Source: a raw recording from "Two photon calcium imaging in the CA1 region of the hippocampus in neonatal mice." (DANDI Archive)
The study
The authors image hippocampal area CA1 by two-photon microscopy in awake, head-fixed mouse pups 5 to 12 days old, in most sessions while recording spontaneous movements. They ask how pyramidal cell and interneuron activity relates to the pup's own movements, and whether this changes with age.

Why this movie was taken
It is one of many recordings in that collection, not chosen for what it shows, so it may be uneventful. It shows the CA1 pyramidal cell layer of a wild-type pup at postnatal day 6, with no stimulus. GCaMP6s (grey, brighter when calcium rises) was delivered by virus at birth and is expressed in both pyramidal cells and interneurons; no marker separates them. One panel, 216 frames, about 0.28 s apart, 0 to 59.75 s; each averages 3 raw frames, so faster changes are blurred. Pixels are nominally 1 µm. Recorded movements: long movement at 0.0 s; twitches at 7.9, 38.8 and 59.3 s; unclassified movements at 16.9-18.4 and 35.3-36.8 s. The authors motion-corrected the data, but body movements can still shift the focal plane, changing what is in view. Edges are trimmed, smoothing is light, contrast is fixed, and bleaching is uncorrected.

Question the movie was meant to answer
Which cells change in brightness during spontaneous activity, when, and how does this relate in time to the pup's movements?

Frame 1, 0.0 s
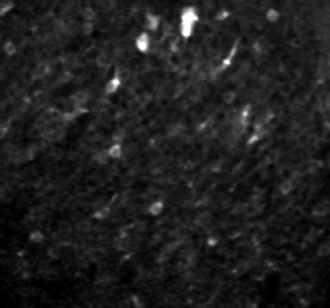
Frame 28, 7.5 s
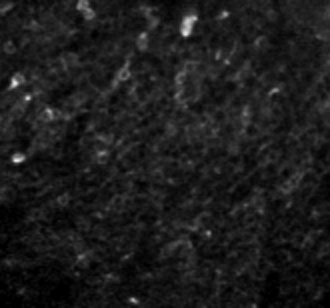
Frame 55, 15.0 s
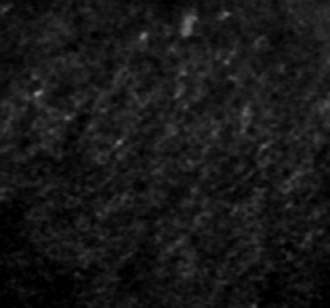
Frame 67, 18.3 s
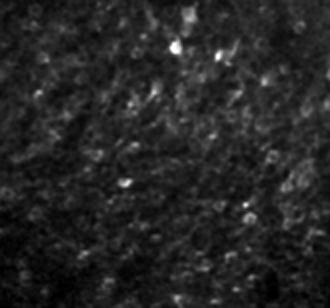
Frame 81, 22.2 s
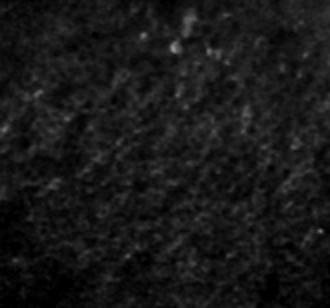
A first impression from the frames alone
The neuron that leads the 16.9 s movement burst appears to be the same elongated cell that joined the earlier twitch burst early. By 16.7-17.0 s one soma and its tapering process are bright while the layer is nearly silent, before the layer-wide rise from about 17.2 s. At 8.3 s, when the layer is only beginning to rise after the 7.9 s twitch, an elongated bright cell occupies what looks like the same place and orientation. It is not evident at 7.5 s. Established knowledge: developing hippocampal networks contain highly connected GABAergic hub cells that can influence synchronous events. Inference: this cell could be a reliable early participant or hub, or it could receive an early copy of the drive that also produces movement. Two events cannot distinguish this from chance.

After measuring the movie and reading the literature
Same neuron in two bursts, early in one
In a six-day-old mouse's hippocampus one neuron lit up in two bursts of activity near movements, but it came early in only one of them and no comparably strong firing was found in later, larger bursts, so it is not shown to be a leader.

The test that would settle this, onset rank over the whole session at the raw frame rate, cannot be run on a 60 s excerpt. The tests that could be run go against a reliable leader.

A neuron with a bright soma and a curved tapering process lights up twice in the first 20 s. The first reader suspected one cell, and the pixels agree for 2 of 2 onsets: the brightenings lie within 0.2 px of each other and correlate at 0.94-0.98 (checks by eye). It is at baseline until 8.1 s, jumps at 8.3 s, and again at 16.4-16.7 s while the field is at its quiet level.

It is ahead in 1 of 2 events. At 16.4 s it is first of 39 participants by the ROI detector, about 0.5 s before the scored movement and 1.4 s before the commonest onset. It is not alone: three weaker places rise in the same frame and another cell at 16.7 s. At 8.3 s, three of 22 participants are already up and eight share its frame. Three-frame averaging hides any order within that frame but could not produce the one-second lead.

The soma surge at 17.2-18.1 s needs care. The soma brightens while the process dims, then loses much of its light in one frame, as do other bright spots. This falls within a movement; I infer a change of focal plane or a second soma. The earlier onset is unaffected.

A leader should recur. The template of its rise finds no later onset. Its own transient, added artificially, was found 22 of 22 times in the 31-37 s activity and 27 of 27 in 50-58 s, and nearly as often at half size; at quarter size, about half were missed in the larger event. So firing of comparable strength was absent, but weak firing is not excluded. In four movies, 13 of 20 detected bursts have some ROI starting at least 1.1 s before the commonest onset: one early cell is ordinary. Shuffles give p = 0.11 and 0.32. Named in advance, this cell would reach p = 0.013, but it was chosen after looking. The cross-movie recurrence test was negative but weak.

The source paper describes population activity around movement, not single-cell order, in the passages read. The nearest opened paper shows identified hub cells timing bursts in slices; neonatal CA1 in vivo recruits cells sparsely and variably.

Seen: one identity, one lead. Untested: cell type, cause, any influence on the burst. Most likely it is an ordinary, sparsely active neuron that fired shortly before one burst.

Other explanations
1. Early member of a build-up, or early copy of the drive to movement and network (about 16%). For: visible 0.5 s before the annotated movement, so feedback from that movement cannot have started it; weaker places rise at f60-62. Against: 1 of 2 events; at 8.3 s it follows the 7.9 s twitch; movements are hand-labelled from piezo traces, so a smaller earlier movement may be missed.

2. Hub or driver neuron (about 3%). For: precedent in immature slices. Against: no firing of comparable size in later, larger events, not early in event 1. Cell type unknown, no perturbation; weak participation below about a quarter size is not excluded.

3. Two different overlapping cells for the two onsets (about 3%). Against: correlation up to 0.98, offset at most 0.2 px. It stays open for the separate soma peak at 17.5 s (row 85, col 155).

4. Focal shift creating the 16.4 s onset (about 1%). Against: surroundings unchanged, before the annotated movement, rise over two to three frames, same footprint as at 8.3 s.

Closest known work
Nearest: PMC7486410 (opened). Stimulating an early-born CA1 GABA cell in P4-5 slices synchronised network events (6 of 6 cells; event onset 2.2 ± 0.9 s later); it also states that CA3 hub cells anticipate and coordinate bursts. Same: a single cell ahead of a CA1 burst at similar age. Differs: slice, identified type, stimulation, repeats; its in vivo data are adult. What is left as new here: only one in vivo anecdote in one P6 pup, one lead in two events.

PMC9762703 (opened): two-photon CA1 in neonatal mice; bursts recruit cells almost randomly (shown for P11), each cell joins about 10% of bursts at P4, with some repeated motifs at P4. Same: sparse, variable recruitment. Differs: ages (P4, P11, P18), mostly under nitrous oxide.

PMC5572250 (opened): review of hub neurons in slices. PMC7438055 (opened): the lab's transient detector; no burst-leader result in passages read.

Abstract only: PMC4949683 (early-born hub cells), PMC3704672 (cells that consistently lead bursts in cultured cortex), PMC10217913 (somatosensory input evokes early sharp waves).

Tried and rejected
Two different cells: rejected for the two onsets. Lateral drift, duplicate frames and saturation: no explanation. Three-frame averaging: cannot create a footprint that is absent from the raw frames, but blurs order below 0.28 s, so no order is claimed within f31. Excerpting: 60 s of a longer session, so recurrence elsewhere is unknown. No projection was used by the movie. The 17.5 s soma peak as a second burst: unsafe. The ROI rise at 32-36 s and 55-60 s as this cell: footprint does not match; the detector's f115 onset near it (33 units) fails the same test. A check crashed and was rerun as a check. Early sets in a check included burst starts and are not used. The cross-movie rank test lacks power for one leader.

